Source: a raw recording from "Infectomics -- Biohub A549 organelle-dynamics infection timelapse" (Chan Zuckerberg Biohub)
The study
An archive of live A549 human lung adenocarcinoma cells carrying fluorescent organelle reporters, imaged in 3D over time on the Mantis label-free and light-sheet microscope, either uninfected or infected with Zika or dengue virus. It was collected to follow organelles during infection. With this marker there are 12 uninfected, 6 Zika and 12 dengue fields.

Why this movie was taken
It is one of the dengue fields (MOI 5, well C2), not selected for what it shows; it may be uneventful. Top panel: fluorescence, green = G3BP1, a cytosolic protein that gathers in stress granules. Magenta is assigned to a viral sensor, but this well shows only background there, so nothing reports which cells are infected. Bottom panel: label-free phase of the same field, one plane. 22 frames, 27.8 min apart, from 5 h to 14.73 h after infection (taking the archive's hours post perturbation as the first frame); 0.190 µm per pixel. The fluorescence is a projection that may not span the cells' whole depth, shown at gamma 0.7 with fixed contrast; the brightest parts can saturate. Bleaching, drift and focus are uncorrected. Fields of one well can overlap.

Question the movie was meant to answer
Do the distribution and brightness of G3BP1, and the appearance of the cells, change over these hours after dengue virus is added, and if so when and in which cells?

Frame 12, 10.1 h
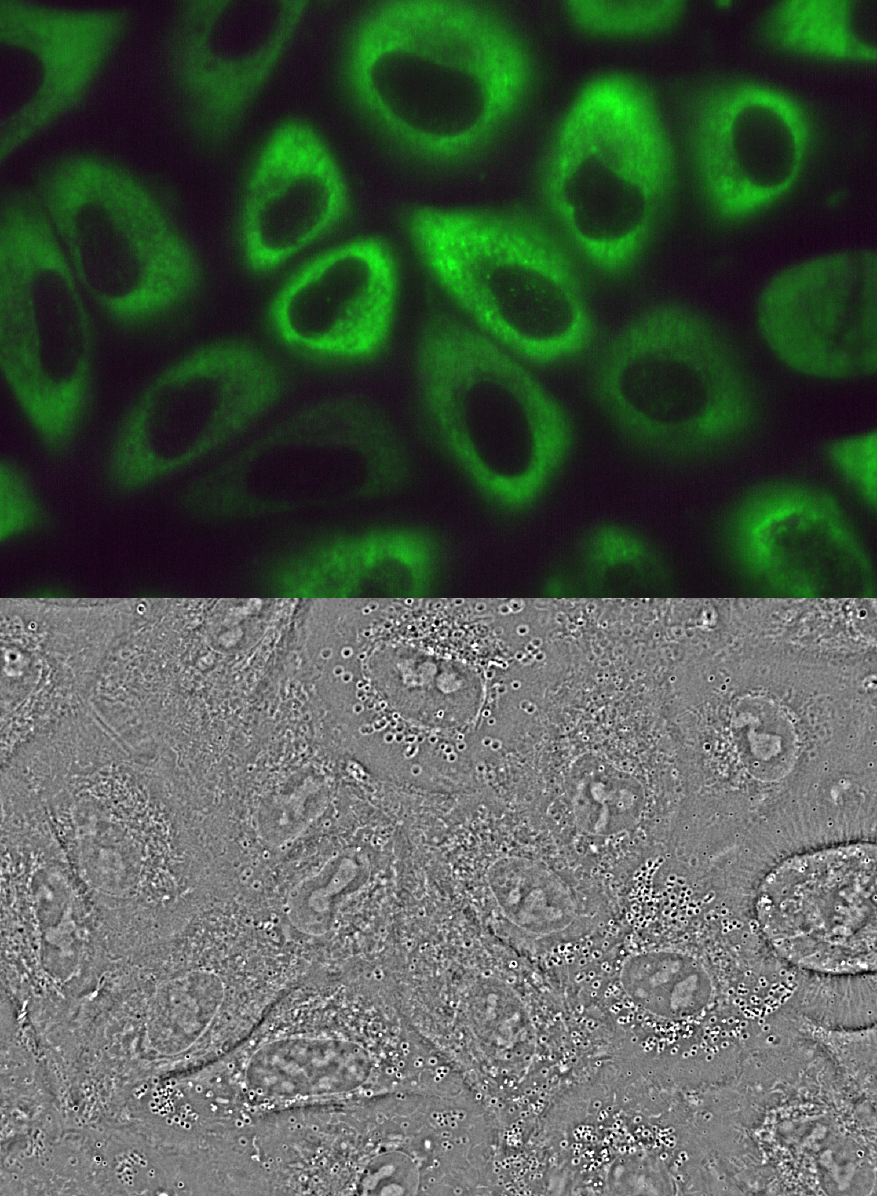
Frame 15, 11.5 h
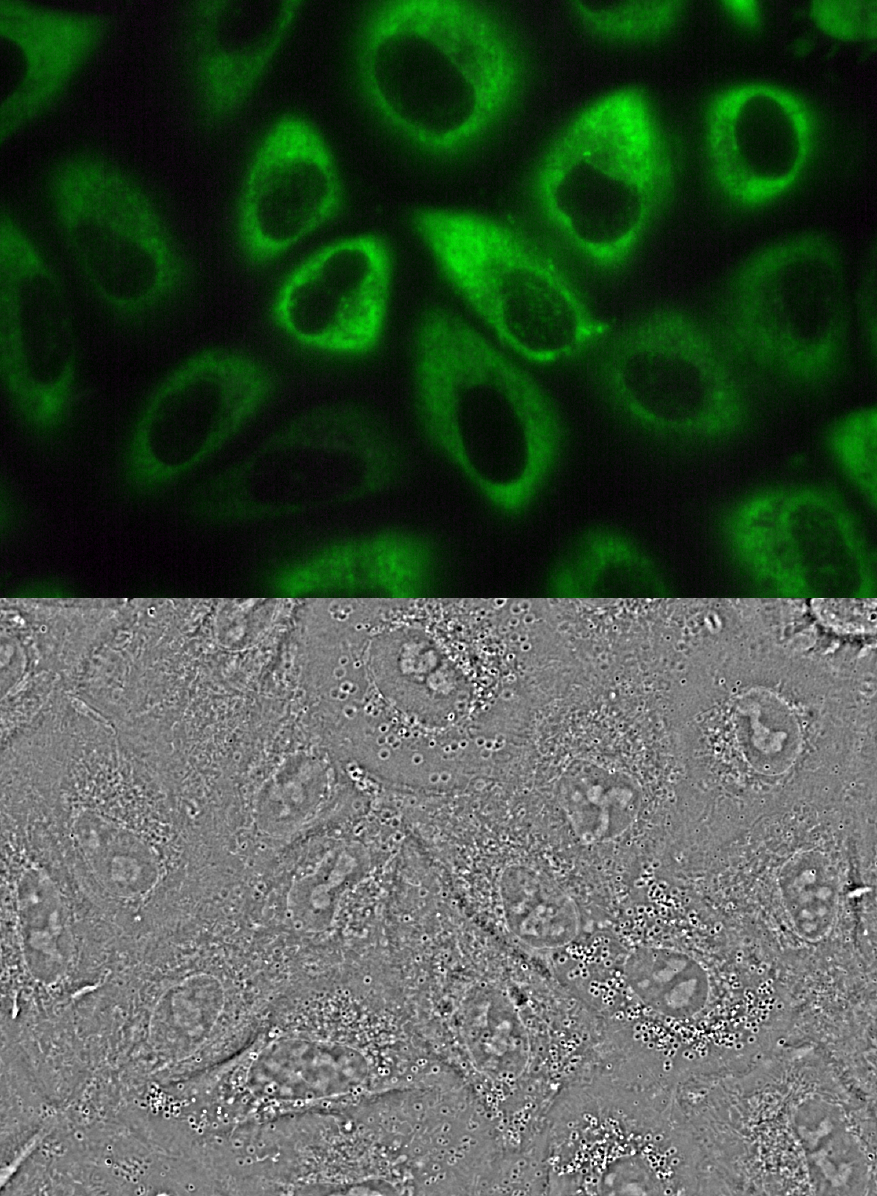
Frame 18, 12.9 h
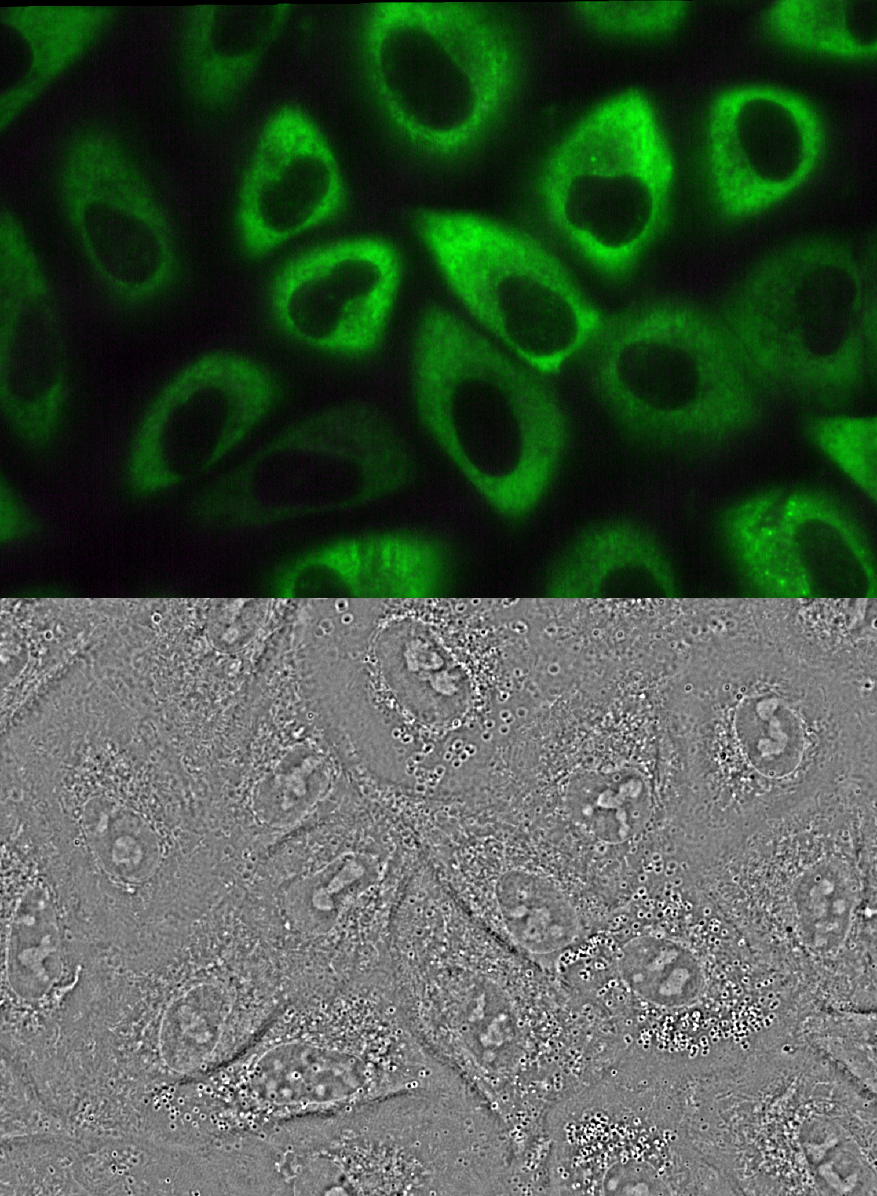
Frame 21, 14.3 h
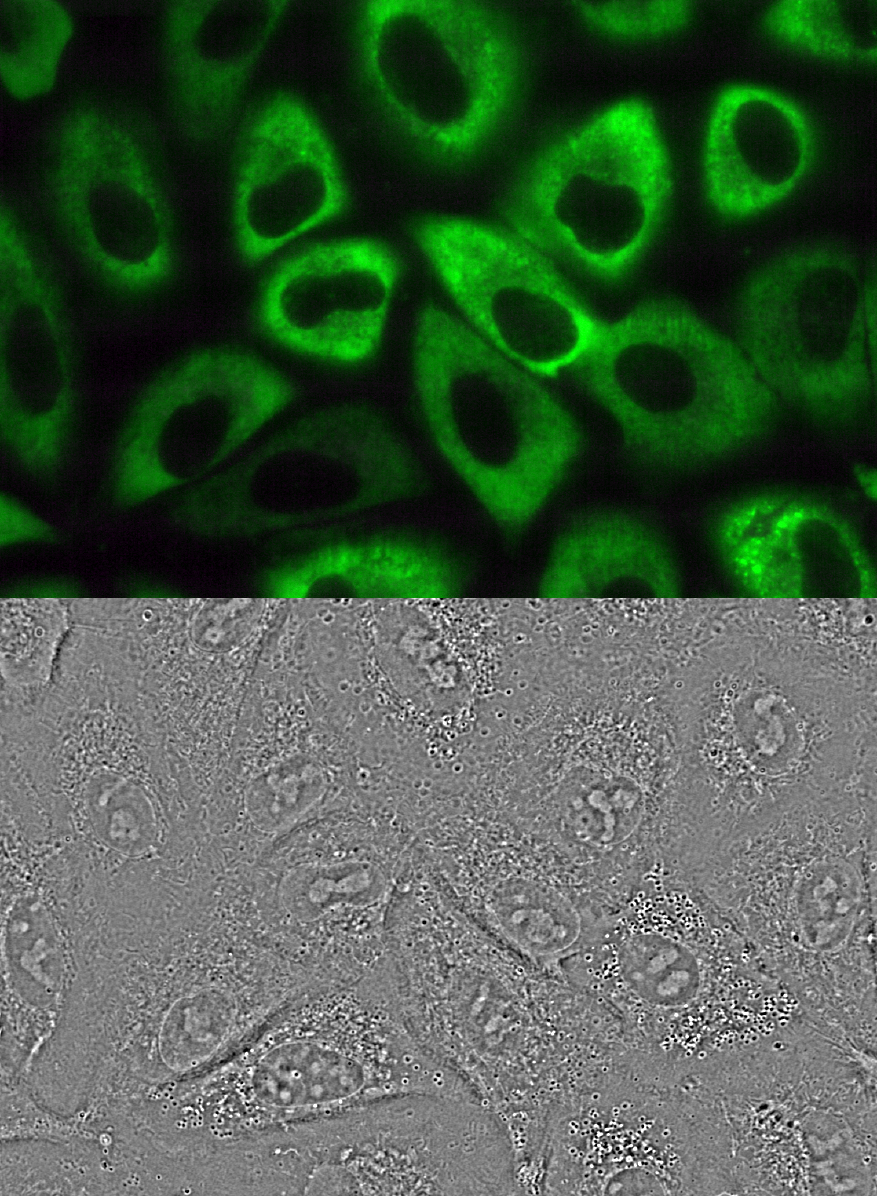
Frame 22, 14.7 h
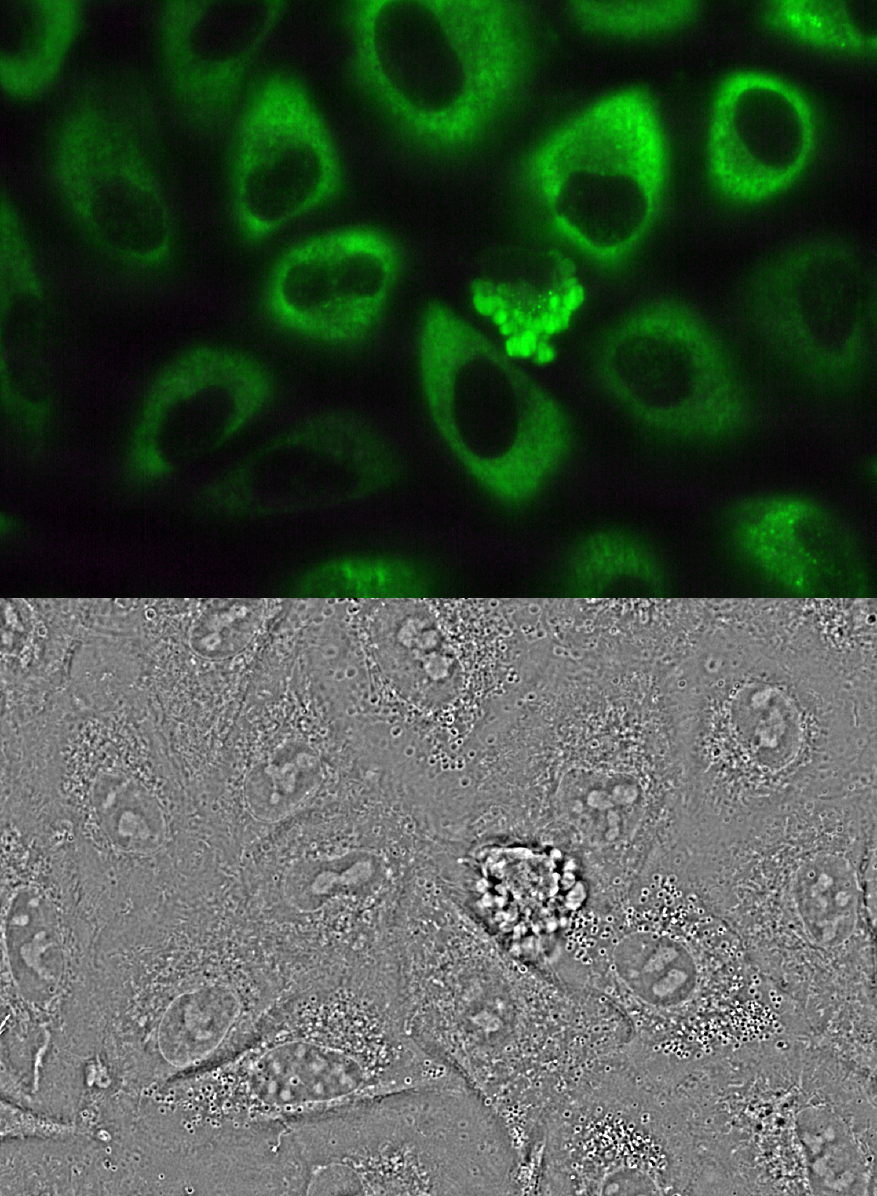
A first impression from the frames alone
One post-mitotic cell switches from smooth G3BP1 to many bright puncta within one interval while its neighbours stay smooth. Seen: cytosol largely smooth at 11.9 h, scattered puncta at 12.4 h, brightest and most numerous at 14.3 h; the nucleus still excludes G3BP1 and the cell stays attached. Known: G3BP1 condenses with mRNA released by translation arrest, and PKR sensing viral RNA can cause this. Inference: this may be a rare infected cell escaping flavivirus suppression of stress granules. Infection is unmarked, and aggregates or crowding between vacuoles remain possible.

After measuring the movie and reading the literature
A few dengue-exposed cells suddenly gain G3BP1 dots
In three of three fields of lung cells given dengue virus, six cells (and a weak seventh) went from mostly smooth G3BP1 to bright cytoplasmic dots about 10.6 to 14.7 hours after infection, usually within one half-hour interval; none was noticed in the sampled frames of two uninfected fields and one Zika field, but those controls were not scored in full.

What could not be tested comes first. Nothing here identifies the dots chemically, no raw stack exists, well C2 has no infection marker, and controls were compared by eye in selected frames because the automatic counters fired on cell edges and debris there.

G3BP1 is normally diffuse and condenses with untranslated mRNA into stress granules (established knowledge). In the focal cell, spots rose from 1-4 at frames 12-16 to 13 at 12.4 h and 24 at 14.3 h, while contrast elsewhere in the field was flat. A neighbour box reached similar contrast, up to 0.53, without a step at that frame, so timing and visible puncta carry the finding rather than an absolute score. A second cell in this movie became punctate over about three intervals.

Counting all dengue fields opened, 6 clear cells and 1 weak one gained puncta in 3 of 3 fields, against 0 noticed in 2 uninfected fields and 1 Zika field. The contrast is suggestive only: two dengue wells, one uninfected well, and no full control count. The number of cells at risk was not counted; automatic segmentation found 20-26 nuclei per frame in C4.

The frames are projections that may miss part of the depth. A cell sinking or rising could reveal granules already present, and the focal cell brightened as its puncta appeared. This is not excluded for it; it is less likely for the C4 bottom-left cell, whose nucleus stays sharp before and after a 2-to-19-spot jump.

The infection link is weak. In C4, one granule cell had red signal in its nucleus from 7.3 h, over five hours before its granules. But two of three granule cells had no clear prior nuclear signal, and only one of four strongly positive nuclei went with granules. How the sensor reports is not described in the record. Dengue exposure is favoured as the cause (about 60%), infection of that same cell less so (about 45%), and PKR or escape from suppression is untested.

The nearest opened paper, PMC5225315, already mentions few, sporadically oscillating stress granules in dengue-infected Huh7 cells. PMC10653888 places PKR-dependent eIF2alpha phosphorylation in A549 after 12 h; the earliest cell here, at 10.6-11.0 h, is slightly early for that. What remains is single-cell timing in A549 and the sensor mismatch. This is a new case of a known kind, to be settled by blinded scoring of all 12 dengue and 12 uninfected fields.

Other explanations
Identity: (a) cytosol crowded between vacuoles/inclusions, or other aggregates, about 15%. For: the focal cell has dark clefts and phase-dark inclusions. Against: clefts preceded puncta, and C4 bottom-left has puncta without clefts. (b) Focus or partial-depth projection, about 10%: for, sharpness and cell position vary, frame 22 is blurred and the focal cell brightens (0.24 to 0.36) as puncta appear; against, puncta persist over six frames, and in C4 bottom-left the nucleus is sharp before and after. Bleed-through is unlikely: C2 lacks the sensor, and in C4 red vesicles predate green puncta.
Cause: spontaneous, imaging-induced or well-specific stress, about 40% against dengue's 60%. For: late onset as light dose accumulates, few controls, one uninfected well, fields compared by eye, and 2 of 3 C4 granule cells lacking clear prior nuclear sensor. Against: not noticed in uninfected fields on the same schedule. Recent division: the focal cell divided about 6.5 h earlier; division history of the other cells was not tracked, so not excluded as a contributor.

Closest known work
Nearest opened: PMC5225315 (Roth 2017; selected passages). Same: dengue and stress granules; it says earlier work (Ruggieri 2012, not opened) found dengue induced 'few sporadically oscillating SGs' in Huh7, though no eIF3B granules were detectable in dengue-infected Huh7 in that study. Differs: Huh7, not A549; sensor timing not in the passages read. Left as possibly new: onset times of individual A549 cells, and the mismatch between sensor and granules (1 of 3 and 1 of 4).
PMC10653888 (opened at passages): A549, dengue 4 and Zika; PKR-dependent eIF2alpha phosphorylation after 12 h, peak 24 h. Timing is roughly compatible, but at least one cell here (C4 bottom centre) had puncta by 10.6-11.0 h; serotype here unknown. The passages do not score granules.
PMC13497286 (opened at passages): live G3BP1 granule kinetics with Semliki Forest and mouse hepatitis viruses; similar method, other viruses.
PMC6613768 and PMC8857493: search abstracts only, on Zika/flavivirus suppression of granules.

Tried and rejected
Spot density at a low threshold did not discriminate (4-9 per 1000 px everywhere). Stricter counters also fired at perinuclear edges, borders and debris in controls: uninfected box B1_1a gave 8-22 spots, contrast up to 0.56; Zika box b gave 8-26 spots, contrast up to 0.74, in boxes that include edges and debris. So there is no valid rate, no denominator and no significance test; absence in controls rests on selected frames by eye. In frame-wide counts, main and dengue fields did not stand clear of uninfected ones. Scripts 17 and 29 returned nothing and were replaced. Automatic nuclear segmentation missed some nuclei. Dissolution at mitosis was dropped as a claim: one weak cell. All tool calls are used, so a blinded control count could not be added.

